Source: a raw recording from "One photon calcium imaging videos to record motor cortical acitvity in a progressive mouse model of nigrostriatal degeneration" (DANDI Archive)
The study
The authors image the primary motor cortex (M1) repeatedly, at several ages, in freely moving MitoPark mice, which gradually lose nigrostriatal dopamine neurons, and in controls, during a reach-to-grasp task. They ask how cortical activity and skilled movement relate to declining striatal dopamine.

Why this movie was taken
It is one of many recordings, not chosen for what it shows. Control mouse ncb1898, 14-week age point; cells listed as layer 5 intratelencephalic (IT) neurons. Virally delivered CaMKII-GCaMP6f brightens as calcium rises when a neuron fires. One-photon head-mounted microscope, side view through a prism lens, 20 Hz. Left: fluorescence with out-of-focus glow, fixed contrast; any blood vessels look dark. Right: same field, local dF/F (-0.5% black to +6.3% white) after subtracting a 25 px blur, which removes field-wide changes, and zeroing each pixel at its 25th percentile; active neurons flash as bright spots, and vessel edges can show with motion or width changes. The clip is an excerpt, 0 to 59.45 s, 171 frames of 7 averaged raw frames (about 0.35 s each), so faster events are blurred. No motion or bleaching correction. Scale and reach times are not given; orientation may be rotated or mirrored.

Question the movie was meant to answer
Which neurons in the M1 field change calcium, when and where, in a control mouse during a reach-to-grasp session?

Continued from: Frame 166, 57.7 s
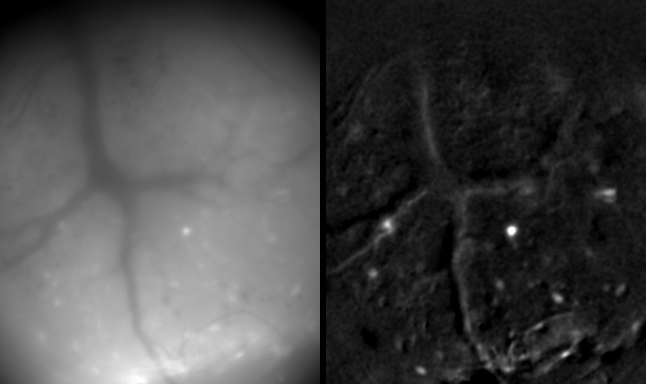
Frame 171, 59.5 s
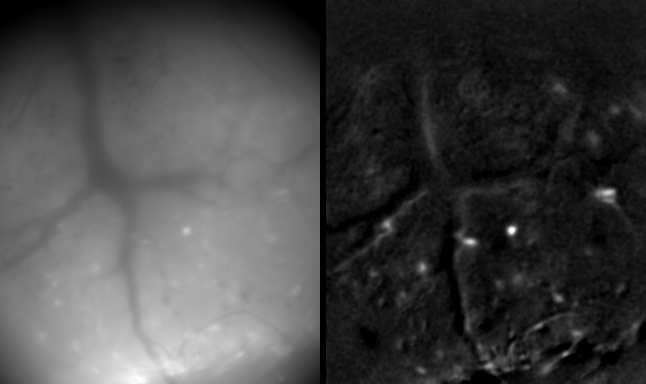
The layer 5 population keeps recruiting neurons as the excerpt ends, while the central cell, falling since 56.0 s, has lost nearly half its calcium rise. A cell beside the descending vessel, level with the central neuron, rises from a faint streak at 58.1 s to one of the brightest sources by 59.1-59.5 s. It strengthens steadily while the vessel flanks fade and then reverse, so it is probably firing; the thin strand arching from it across the vessel at 58.8 s could be its dendrite or vessel edge.

Across the vessel, one cell rises from 58.1 s and stays raised, whereas a smaller one nearby appears at 58.4 s and weakens by 59.1 s. The blurred cell below the central neuron, quiet for a long time, also begins to rise after 58 s.

The wedge keeps gaining calcium, and its stripes survive at 58.1 s when the outlines vanish, so they belong to the cell or to two close cells. A thin process curves from it from 58.4 s, probably a dendrite. Diffuse sources above the branch emerge by 59.5 s, but displacement leaves them uncertain. Without reach times, none of this can be assigned to movement.

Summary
Layer 5 IT neurons link cortical areas and project to striatum; when they fire, calcium enters and GCaMP6f brightens. Here activity stayed sparse and kept changing membership. At 0-3 s the central neuron, a pair near the branch tip and cells across the descending vessel were active, then faded by 11.5 s. Cells above the side branch followed, one gaining very high calcium between 17 and 21 s. The central neuron returned with peaks at 28.7, 42.0 and 56.0 s, each after a rise of about 2-4 s that implies repeated firing. Recruitment widened at 35-38 s. The outer edge cell burst at 47-48 s, and the inner edge cell and adjacent pair peaked together at 52.5 s. Falls were slow, with time constants mostly between 2 and 7 s, and repeated peaks of one cell fell at similar rates. Lingering brightness therefore mainly shows slow clearance, and rises are the better sign of firing. Small tissue shifts, up to about 1.7 pixels, made vessel outlines come and go.

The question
Partly answered. The movie shows where and roughly when compact neurons gain calcium: the central cell (14.0, 28.7, 42.0, 56.0 s), the branch-tip pair (1.8 s), the far upper group (16 s), the cell above the branch (15 and 17-21 s), the wedge beyond the branch tip (9.8, 14.7, 24, 39, 46.5 and after 56 s), cells around the descending vessel (37-39 s), edge cells, and a vessel-side cell at the end. Sources that keep their place relative to the vessels are the most secure; lower loops and vessel-flank streaks are not. Averaging hides spike order, display saturation hides peaks, and blur subtraction removes any field-wide change. Dark somata mostly mark cells below their own percentile zero, not inhibition. Without reach times, no activity can be assigned to movement, and one control excerpt cannot show a dopamine effect.

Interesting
1. The central neuron peaked at 14.0, 28.7, 42.0 and 56.0 s, 13-15 s apart. One small cell below it, near the descending vessel, repeated every 8-9 s, while most other sources with several peaks were irregular. The different periods argue against one common task cycle. Confidence is low with four peaks each and many cells examined. Test by autocorrelating the full session, aligning it to reach video and comparing with shuffled traces.

2. Each cell kept its own rate of decline across its episodes, and most were far slower than the roughly 0.35 s half-decay reported for virally expressed GCaMP6f in visual cortex [PMC4177405]. Two other control recordings gave similar, slightly faster declines. Differences in indicator level or calcium handling could explain this. Confidence is high that declines are slow and moderate that clearance, not tapering firing, sets them. Test by recording spikes alongside fluorescence in the same cells.

3. The adjacent pair rose in the same steps every time, with one spot fading faster. It may be two coupled cells, or one neuron's soma and a smaller compartment. Confidence is high for matched timing and low for the explanation. The outer edge cell's rises did not follow the pair's, whereas the inner edge cell's sometimes did. Test with two-photon imaging of sparsely labelled cells.

